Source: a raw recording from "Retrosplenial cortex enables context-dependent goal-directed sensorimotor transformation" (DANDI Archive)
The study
Thirsty head-fixed mice learn to lick for water after a brief whisker deflection, but only while one of two background noises plays; licking after a tone is always rewarded. The authors ask how context changes cortical activity flow from sensation to movement.

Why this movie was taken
One of many sessions, not chosen for its content; a calcium-insensitive control with a local blue laser. Awake mouse PB198, probably without ChR2; marker tdTomato (line inferred), so changes reflect blood, movement or stray light, not calcium. One dF/F panel: left dorsal cortex through the skull, anterior right, lateral up, midline along the bottom; top right corner outside the brain. Single cells not resolved. Pixels 27.8 µm; 0.1 s per frame (5 raw frames averaged), smoothed, -1.7% black to +5.9% white, no haemodynamic correction here. Four 5 s trials are joined, so the picture jumps at 5, 10 and 15 s. Brown noise (whisker rewarded). Whisker deflections at 1, 11 and 16 s, first licks ~1.3, 11.5 and 16.6 s, with water; no stimulus or lick response at 6 s. Laser for 1 s: from 1 s at x 27%, y 89%; from 11 s at x 16%, y 74%; from 6 and 16 s at a control site just off the left edge. Other movements are not listed.

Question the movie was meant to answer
Without a calcium signal, does brightness change around the laser, whisker stimulus or licking, and where and when?

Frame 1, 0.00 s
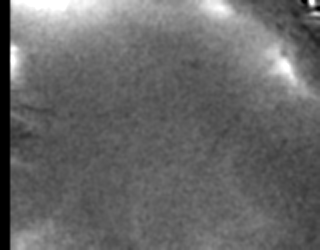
The dorsal cortex of this awake, thirsty mouse contains the areas that turn a whisker deflection into a lick: whisker sensory cortex laterally, frontal and motor areas anteriorly, and association areas toward the posterior midline. In a trained mouse, activity is expected to pass from sensory toward motor cortex when brown noise marks the whisker as rewarded. Here the cells presumably carry tdTomato, which does not report calcium, so spikes cannot brighten it directly. Haemoglobin absorbs its excitation and emission light, so vessel dilation or added blood volume should dim the tissue, typically over about a second after activity; brain or body movement can shift brightness faster. A blue laser spot near the posterior midline, arriving with the whisker deflection at 1 s, will add a test for stray light or fluorescence excited by the laser.

Now, before stimulus and laser, most of the cortex is nearly uniform, with no discrete focus in its interior. The lateral margin is already brighter, strongest posterolaterally and in patches along the anterolateral edge, while fine paired dark and light streaks lie at the posterior edge. Slight displacement of the brain and its vessels probably explains these edges, though a blood-volume difference from baseline is possible. None of this can be a response to the coming events.

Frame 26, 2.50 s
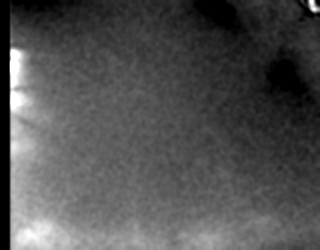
The mouse is probably already moving before the whisker deflection, and a larger movement of the brain and its vessels begins around the deflection, before the first lick at about 1.3 s. The anterolateral margin is dark at 0.1-0.3 s, bright at 0.4-0.7 s and dark again at 0.8 s, reversals too early to be a whisker response and too fast for blood volume alone. In other mice, licking and chewing are among the strongest drivers of brain movement (PMC12119086).

The posterior midline brightens from 1.1 s, and by 1.2 s the anterolateral margin has gone dark again. At 1.5 s the midline cortex jumps by about 1.5%, strongest at its posterior end, and the posterolateral margin then darkens until 2.1 s, while the anterolateral margin keeps reversing. Fine branches entering the midline, probably draining veins, brighten with it. Displacement, less blood in these veins or a change of focus could each contribute.

The blue laser adds no local focus at its posterior midline target, and the midline signal outlasts it, high until 2.2 s and largely faded by 2.5 s. Whisker cortex shows no separate focus, and the interior is only slightly dimmer at the end.

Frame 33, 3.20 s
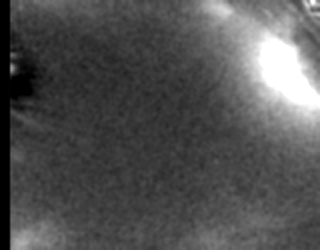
The mouse is probably still licking or moving its jaw and face, shifting the anterolateral edge of the cortex or the muscle beside it. This margin goes from dark at 2.5 s to very bright at 2.6 s, dark again at 2.8 s, then bright and widening from 3.0 to 3.2 s. Blood volume is unlikely to reverse within 0.1-0.2 s, and the laser has been off since 2 s. Mice typically lick several times per second, so 0.1 s averages could blur or alias that rhythm.

The posterior edge stays bright until 3.1 s and is dark at 3.2 s. It does not follow the anterolateral reversals, so a single rigid tilt is too simple.

The cortical interior takes part as well. Most of its dimming comes in one step, about 0.5% between 2.9 and 3.0 s, just as the front margin turns bright and the midline loses its signal. So abrupt a fall fits movement better than blood arriving about 2 s after the deflection, although blood may add to the slower drift before it. Whisker cortex shows no separate focus.

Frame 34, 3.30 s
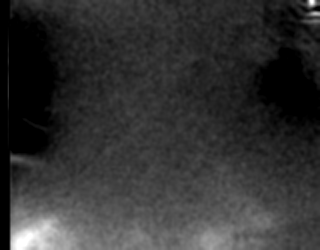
The mouse probably makes another quick jaw, face or body movement, which shifts the brain or nearby muscle again. Within 0.1 s the anterolateral margin falls from above +5.9% to below -1.7%, a swing of at least 7.6%, while the dark zone at the posterior edge spreads into the cortex. Blood volume cannot plausibly change that much so quickly.

The midline cortex brightens at the same time, most at its posterior end, with a weaker patch further anterior. This only partly resembles the pattern seen around the first licks: the midline is bright and the front dark, but the midline rise is weaker and the posterior edge, bright then, is now dark. The brain has therefore probably moved to a different position. The laser has been off for over a second, so this pattern at least does not need laser light.

The central cortex, including the whisker area, stays modestly dim with no separate focus. A slow increase in blood could still underlie that dimming, but one 0.1 s step cannot test it.

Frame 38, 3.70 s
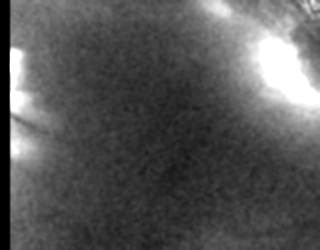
The mouse probably moves one way, briefly holds, then moves back, carrying the brain or nearby jaw muscle with it. The anterolateral dark zone spreads far into frontal cortex by 3.4 s and persists at 3.5 s, while the posterior midline peaks at 3.4 s. A bright patch then appears at the anterolateral margin at 3.6 s and far exceeds +5.9% by 3.7 s, as the midline loses its bright signal. Blood volume cannot plausibly reverse this fast, and neither laser nor whisker stimulus is present.

At the posterior edge, which itself turns from dark to bright by 3.7 s, a fine, probably vessel-related streak changes from bright to dark, as expected if a fixed structure shifts against its baseline position. The front margin and posterior edge now oppose the midline, which suggests a roll or bulging, although these edges did not always move together earlier.

Frontal and medial cortex clearly take part, and the central cortex reaches its dimmest level of this trial at about 3.6 s, during the same movement. The central dimming therefore remains weak evidence for added blood. Whisker cortex still shows no separate focus.

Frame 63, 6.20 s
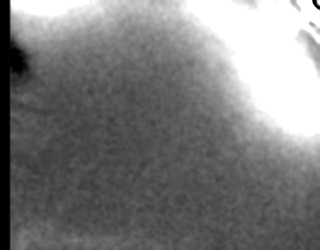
The mouse probably keeps making quick movements late in the first trial, then stays much stiller in the second. The posterior edge falls from well above baseline at 3.8 s to below -1.7% at 3.9 s and stays broadly dark, while the posterolateral margin remains modestly bright. The anterolateral bright zone expands and shrinks by about half on alternate frames until 4.2 s, too fast for blood and possibly a blurred licking rhythm. The fine, probably vessel-related streak also reverses contrast, favouring displacement. The central cortex recovers mostly in one step of about 0.7% at 4.2 s, so posture explains this better than blood clearance.

The change at 5 s is a trial join, not a response. The second trial already begins with bright lateral margins, so the mouse probably holds a different position from baseline, although a blood difference is possible. This pattern remains nearly steady through 6.2 s, without the earlier abrupt reversals. The laser, on since 6 s just beyond the posterior edge, adds no visible glow there, though a slower vascular effect cannot yet be judged.

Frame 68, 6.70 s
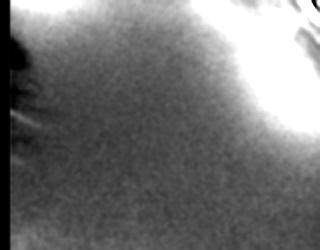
The mouse probably stays nearly still until 6.6 s, then makes a small movement that shifts the posterior edge of the brain and its vessels. Within the last 0.1 s, a fine bright streak, probably related to a vessel, appears there between newly dark bands. So sharp a change along fixed fine structures favours displacement over a change in blood volume.

The nearby control laser has been on since 6 s, so its onset does not explain a step at 6.7 s, and dark bands are not what added stray light would produce. With no whisker deflection or licking in this trial, neither event is needed for such edge signals.

The central and posterior medial cortex dims gradually, by about half a percent, from 6.2 to 6.6 s while the bright anterolateral zone slowly retreats. Added blood or slow settling of posture could explain this; blue light can dilate vessels in mice without opsins (PMC5290324), but the dimming is not centred near the laser. The medial cortex then regains its level within 0.1 s at 6.7 s, which favours movement for at least part of it. Whisker cortex shows no separate focus.

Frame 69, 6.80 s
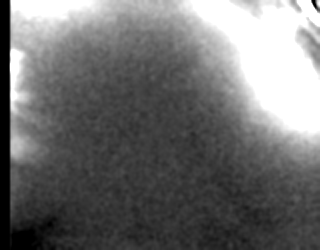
The mouse probably reverses or rebounds from the small movement that began at 6.7 s, shifting the back of the brain the other way. In 0.1 s the posterior edge goes from below -1.7% to above +5.9% in places, and its fine, probably vessel-related streak turns from bright to faintly dark. At the same time the posterior midline, slightly bright before, falls below -1.7%. Blood volume alone is very unlikely to swing in opposite directions this fast at neighbouring sites.

The control laser lies near the brightened edge, but it has been on since 6 s and steady light would not produce this step. Movement could redirect some of its light, though added light cannot explain the midline darkening.

The posterolateral margin rises slightly and the anterolateral zone barely changes in extent, so the visible disturbance is mainly posterior, although saturation could hide a change at the front. The medial cortex dims by about 1% and the central cortex by a third of that, too quickly to attribute to blood alone. Whisker cortex shows no separate focus, and this trial has no whisker deflection or lick response to explain the change.

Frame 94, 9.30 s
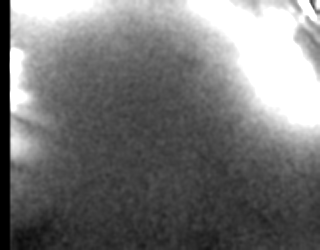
The mouse stays comparatively still for the rest of this trial without a whisker deflection or lick response, although its cortex still fluctuates weakly. The medial and central cortex is dim at 7.2 s, brightest near 8.2 s and dimmest at 9.0 s; it then regains about half a percent in 0.1 s at 9.2 s. The slow rise could be spontaneous blood-volume change, as is known in awake cortex, but steps this abrupt favour breathing, pressure or posture. At the 9.0 s minimum the posterior midline is below -1.7% and fine dark branches, probably draining veins, appear beside the midline, as extra venous blood or a change of focus would produce. The dimming returns almost 2 s after the control laser ends at 7 s, so it need not be light-evoked vessel dilation.

The posterior edge keeps the brightness it gained at 6.8 s long after the laser goes off, so sustained stray light cannot explain that signal. Both lateral margins hold nearly the same pattern, consistent with a maintained displacement from baseline. At the posterior edge, a fine dark streak, probably a vessel, sharpens and fades, suggesting small residual movement. Whisker cortex shows no separate focus.

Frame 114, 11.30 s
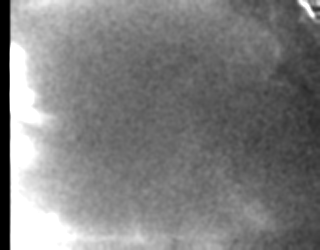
The mouse probably begins its movement toward the spout just after the whisker deflection at 11 s and before the first lick at about 11.5 s. The medial cortex brightens and the bright anterolateral zone shrinks from 11.1 s. By 11.3 s that margin has fallen from above +5.9% to near or slightly below the frontal level, while the posterior midline has risen from below -1.7% to above +5.9%. The midline-bright half of the first trial's pattern has returned, but the posterolateral margin is still bright. Jaw, face or body movement again fits better than slow blood change; a startle to the deflection is an alternative.

The blue laser also came on at 11 s, but its target shows no separate focus, and added light cannot darken the anterolateral margin. It could still contribute to the modest brightening of the central cortex. Whisker cortex shows no distinct focus.

Before this, the join at 10 s leaves the bright lateral margins almost unchanged, suggesting a similar quiet posture. The medial cortex dims by about 1% at 10.3 s and more by 10.6 s, along branches that are probably draining veins, and partly recovers by 11.0 s. Extra venous blood or a small change of focus could explain this.

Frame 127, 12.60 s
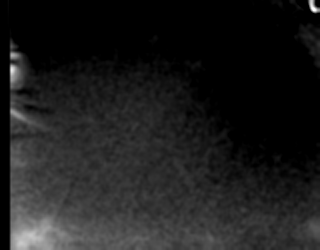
The mouse begins licking in this interval (first lick about 11.5 s), and its jaw, face or body movement probably displaces the brain or nearby muscle repeatedly. A dark zone spreads from both lateral margins into frontal cortex by 11.4 s, just before the first lick, and lifts at 11.6 s, leaving a bright patch near the anterolateral margin. The dark zone returns along the whole lateral side by 12.0 s, easing slightly at 12.4 s and covering most of frontal cortex at 12.6 s. Blood volume alone is unlikely to reverse this fast. Fine, probably vessel-related streaks sharpen at the posterior edge, favouring displacement, while branches entering the midline brighten, as if their veins held less blood or shifted in focus.

The central cortex dims by roughly 2% between 11.3 and 12.6 s, while the midline fades but stays brightest. About 0.7% of this falls in the single step to 11.4 s, so movement must account for part of it; added blood could contribute to the slower decline from 12.0 s. The laser ended at 12 s, too late to explain that first step. Neither the laser target nor whisker cortex shows a separate focus.

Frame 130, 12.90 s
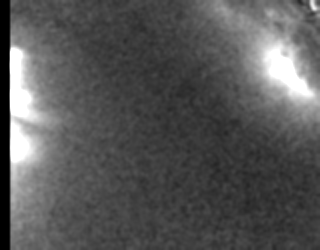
The mouse probably shifts or relaxes its jaw, face or body again, carrying the brain or nearby muscle back toward the bright-margin position of its quieter periods. The anterolateral dark zone is already shrinking at 12.7 s, a bright patch replaces it at 12.8 s, and by 12.9 s that patch exceeds +5.9%. This swing of at least 7.6% within 0.2 s is too fast for blood volume, and the laser has been off since 12 s.

The midline cortex loses its bright signal by 12.8 s, but the posterolateral zone stays dark until then and clears only by 12.9 s, as the posterior edge brightens strongly. This lag argues against a single rigid tilt. Fine, probably vessel-related streaks there also change contrast.

The central cortex brightens modestly from 12.8 to 12.9 s, so at least part of the dimming I linked to added blood probably reflects position. Whisker cortex shows no separate focus.

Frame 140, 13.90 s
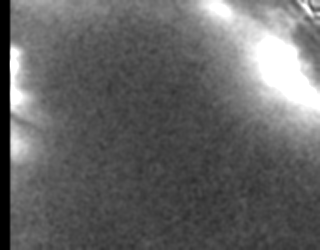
The mouse probably makes two abrupt jaw, face or body movements before regaining its bright-margin position, perhaps while still consuming water. The anterolateral margin stays bright until 13.1 s, then falls from above +5.9% to below -1.7% by 13.2 s as the posterior midline brightens through 13.3 s. Most of this dark zone has lifted by 13.4 s, but at 13.5 s a larger one covers much of frontal cortex, this time with little midline brightening. A weak bright patch returns at 13.6-13.8 s, and the margin exceeds +5.9% again by 13.9 s. Blood volume cannot plausibly drop and recover this way, and the laser has been off for over a second.

The posterior edge stays bright throughout and spreads while the front is dark, and the posterolateral margin is darkest at 13.5 s. The two front excursions therefore differ at the midline, so different parts of the brain or its surroundings probably move.

The central cortex brightens until 13.3 s, loses about 0.8% in the single step to 13.4 s, and partly recovers by 13.9 s. Its level keeps shifting with posture, which further weakens a blood-volume reading. Whisker cortex shows no separate focus.

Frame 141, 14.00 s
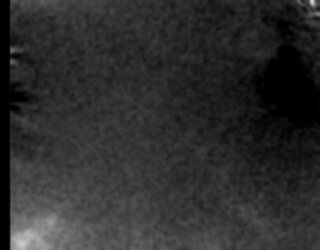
The mouse probably makes another abrupt jaw, face or body movement, leaving the bright-margin posture it had just regained and displacing the brain or nearby muscle again. Within 0.1 s the anterolateral margin swings from above +5.9% to below -1.7% and the posterior midline brightens, as it did at the front and midline at 13.2 s. Blood volume cannot plausibly change this fast, and the laser has been off for 2 s.

The posterior edge, which stayed bright during that earlier swing, now loses its bright signal together with the anterolateral margin, leaving fine dark and light streaks, probably vessels shifted against their baseline position. The two edges therefore have no fixed relation. The posterolateral cortex falls by about 2% to near the central level, a smaller drop than at the front, so the lateral side does not move as one unit.

The central cortex, including the whisker area, dims diffusely by somewhat under 1% in the same step, with no separate focus. A drop this abrupt again favours movement over added blood.

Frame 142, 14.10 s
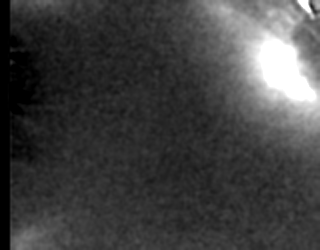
The mouse probably reverses its jaw, face or body movement within 0.1 s, carrying the brain or nearby muscle back across its baseline position. The anterolateral margin jumps from below -1.7% to above +5.9% and the posterior midline loses most of its brightness, so the 14.0 s excursion was brief. Blood volume cannot plausibly make this swing of at least 7.6%, and the laser has been off for 2 s.

The return is incomplete: the posterior edge stays dark, its dark zone broadens, and its fine, probably vessel-related streaks fade. The back of the brain therefore does not simply follow the front, again arguing against one rigid tilt.

The bright signal grades inward into frontal cortex but ends more sharply on its outer side, as might happen if tissue or muscle shifts along the brain's border. The central cortex, including the whisker area, stays dim or dims slightly further rather than rebounding, so movement explains its level less clearly than the margin's; added blood remains possible.

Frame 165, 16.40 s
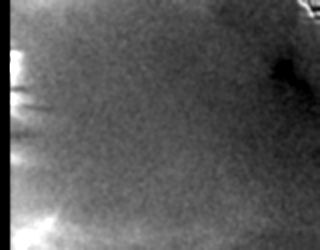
The mouse probably starts moving toward the spout after the third whisker deflection, at 16 s, and before its first lick at about 16.6 s. The medial cortex brightens from 16.2 s; by 16.4 s the anterolateral margin has fallen from above +5.9% to below -1.7%, the posterior midline has made the opposite swing, and the posterolateral margin has lost most of its brightness. This resembles 11.3 s, so jaw, face or body movement, or a startle to the deflection, again fits better than slow blood change.

The laser now aims at the control site, as in the second trial, where no such swing followed its onset. The pattern therefore follows the whisker and lick events more closely than the laser, although stray light could add to the posterior edge. Whisker cortex shows no separate focus.

Earlier, the mouse probably held one posture from about 14.3 to 14.9 s, with the front margin broadly bright and the posterior edge dark. After the join at 15 s it stays fairly still until 15.7 s. The posterior edge then flashes bright at 15.8 s, and the medial cortex loses over 1.5% by 15.9 s, with dark branches, probably draining veins, at the midline. A small movement or breath may briefly fill these veins or shift their focus.

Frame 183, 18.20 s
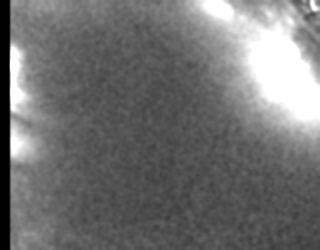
The mouse is now licking (first lick about 16.6 s), and its jaw, face or body movement probably displaces the brain or nearby muscle as in the two earlier licking trials. At 16.5-16.6 s a dark zone covers both lateral margins and most of frontal cortex, already present just before the first lick. It lifts at 16.7 s as the midline cortex brightens along most of its length, and a bright patch exceeds +5.9% near the anterolateral margin at 16.8 s. The dark zone returns by 17.3 s, eases at 17.6 s, deepens at 17.8 s and recedes by 17.9 s. By 18.1 s the anterolateral margin exceeds +5.9% again with only a weak posterior midline signal left, probably as the mouse regains its bright-margin posture. First returns to a very bright margin came 1.3-1.4 s after first lick in the other two trials.

The midline signal accompanies licking with all three laser targets but not the same control laser at 6 s, so laser light does not explain it. The posterior edge stays bright after the laser ends at 17 s.

The central cortex dims by about 1% from 16.4 to 17.3 s and recovers by 18.2 s, partly in abrupt steps; added blood may contribute, but movement confounds it. Whisker cortex shows no separate focus.

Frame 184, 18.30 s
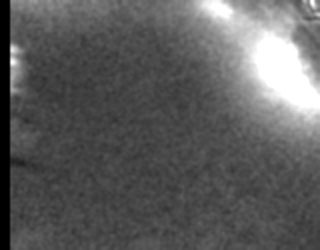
The mouse probably makes a small, quick movement while its front margin stays bright, with the clearest shift at the back of the brain. Within 0.1 s the posterior edge falls from above +5.9% to near its surroundings over most of its length, leaving only small bright remnants laterally. The anterolateral bright zone shrinks by about a third and stays above +5.9%; because its core is saturated, its true fall is unknown, so the front may be moving as well.

The fine dark streak between the two bright posterior patches nearly fades, while another emerges at the medial border of the lost patch. Both are probably vessels changing contrast as they shift against their baseline position. A fall this fast and local is unlikely to be blood volume, and the control laser nearby has been off since 17 s, so lost laser light does not explain it.

The central cortex, including the whisker area, dims diffusely by roughly half a percent or less, with no separate focus. This abrupt step fits movement better than added blood.

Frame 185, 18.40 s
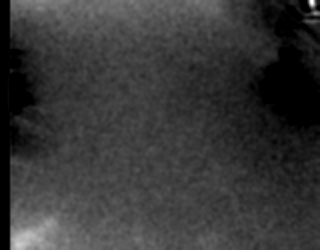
The mouse probably makes a larger jaw, face or body movement, perhaps as licking continues, and loses the bright-margin posture it had regained by 18.2 s. Within 0.1 s the anterolateral margin falls from above +5.9% to below -1.7%, with dimming that reaches into frontal cortex, while the posterior midline brightens. Blood volume cannot plausibly change this fast, and the laser has been off for 1.4 s.

The posterior edge also drops below -1.7%. It had already dimmed at 18.3 s, when the bright front zone shrank too, so that small step was probably the start of this movement. Whether the back truly led is unclear, because the saturated front could hide an early fall.

The posterolateral margin stays modestly bright, unlike the dark lateral side during earlier licking and unlike 14.0 s, when it fell to the central level. The mouse therefore repeats similar front and midline displacements without reproducing the whole pattern. The central cortex, including the whisker area, changes by only about 0.2% and shows no separate focus, so the swing is mainly at the edges.

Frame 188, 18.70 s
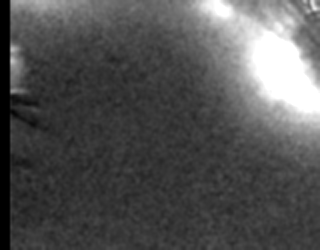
The mouse probably reverses its jaw, face or body movement and then settles more gradually into its bright-margin posture. The anterolateral margin jumps from below -1.7% at 18.4 s to above +5.9% in a small core by 18.5 s, then the bright zone widens into frontal cortex through 18.7 s. The first step is too fast for blood volume, and the laser has been off since 17 s.

The back of the brain lags: its edge is still partly dark at 18.5 s and brightens only by 18.6 s, when fine dark streaks, probably displaced vessels, sharpen beside it. The posterior midline loses its brightness over 0.3 s. The front, back and midline therefore return on different time courses, which one rigid tilt would not produce.

The central cortex, including the whisker area, dims slightly and shows no focus. It brightened during the similar return at 12.9 s, so posture alone may not set its level; added blood remains possible.

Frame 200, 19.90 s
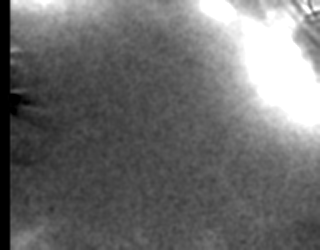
The mouse probably settles into a steadier posture late in this trial, with its brain or nearby muscle held away from the baseline position. The bright anterolateral zone widens until 18.9 s and stays above +5.9%, without the earlier dark reversals, although it shrinks by more than half between 19.4 and 19.6 s before regrowing. Small movements therefore continue. The posterior edge loses its lateral bright patch by 19.3 s while a dark zone deepens around its probable vessel streaks, easing slightly by 19.9 s. This front-bright, back-dark state partly resembles 14.5-14.9 s, but the back is less dark, so the posture is similar and not identical.

The central cortex, including the whisker area, is dimmest around 19.2 s and brightens diffusely by roughly half a percent between 19.7 and 19.9 s. Blood clearing after licking could contribute, but most of that rise comes in 0.1 s; slight movement or breathing is likelier. A weak posterior midline patch comes and goes, present at 19.0 s, absent at 19.2 and 19.7 s, and back at 19.9 s.

With the laser off since 17 s, laser light explains none of this. Across the four trials, the largest swings accompany licking, and whisker cortex never shows a separate focus.

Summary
In this task, activity should pass from whisker cortex toward frontal and motor cortex before licking. The presumed tdTomato cannot report that activity, so the movie mainly shows the mechanics and perhaps the blood of a behaving brain.

Around each rewarded deflection, probable jaw, face or body movement displaced the brain or nearby muscle. The midline cortex brightened and the lateral and frontal margins darkened (1.2-2.5, 11.3-12.6, 16.4-17.3 s), with dark-bright reversals at the front. The mouse then returned toward a bright-margin posture, interrupted by reversals within 0.1-0.2 s (3.2-3.7, 13.1-14.1, 18.3-18.7 s). Without deflection or lick response (5-10 s), the lateral margins stayed nearly steady, but the posterior edge switched from dark to bright at 6.8 s and stayed so.

The midline signal is partly vein-shaped: branches entering the midline brighten with it and darken in quiet dips (9.0, 10.6, 15.9 s), as changing venous blood or focus would produce. The central cortex dimmed by roughly 2% from 11.3 to 12.6 s, partly in abrupt steps, so blood and posture remain mixed.

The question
Brightness does change without a calcium signal, by at least 7.6% at the anterolateral margin, with strong changes at the posterior midline and posterior edge. The largest changes fall around licking and begin 0.1-0.3 s after the deflection, before first lick in all three trials (1.2, 11.3, 16.4 s). Front-margin reversals at 0.1-0.9 s need neither stimulus nor laser.

The laser produces no distinct focus at either visible target: local contrast stays within about 0.3%, against over 1% in a jRGECO1a mouse measured the same way. The control laser alone leaves the lateral margins steady (6.2 s), whereas the same laser with deflection and licking accompanies the swing (16.4 s). In another session from this mouse, rewarded tones without laser or whisker deflection gave the same pattern before first lick, while one unrewarded deflection without licking left the midline nearly unchanged. Whisker cortex shows no separate focus. Few trials and saturated margins leave startle and lick preparation unseparated, and weak laser effects untested.

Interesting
1. The mouse probably begins its action before tongue contact: the midline brightens before first lick after whisker or tone, with or without the laser. I am fairly sure of the timing, less sure whether startle contributes. Jaw and face video or muscle recordings, with more deflections that evoke no lick, would separate these.

2. The front and back of the brain do not move as one. At 18.5 s the posterior edge lagged the front, and it was bright during one front excursion (13.2 s) and dark during another (14.0 s). This could mean flexible displacement beneath the skull, or jaw muscle acting beside it; licking and chewing are known drivers of brain movement (PMC12119086). I am moderately sure that one rigid tilt is insufficient. Tracking vessels and skull landmarks in fast raw images would test it.

3. Draining veins beside the midline seem to brighten as the mouse acts and darken during quiet dips. Movement or pressure may empty and refill them, but a change of focus could look alike, so my confidence is moderate to low. Reflectance imaging at haemoglobin-absorbing wavelengths, with breathing recordings and a focus measure, could test this.

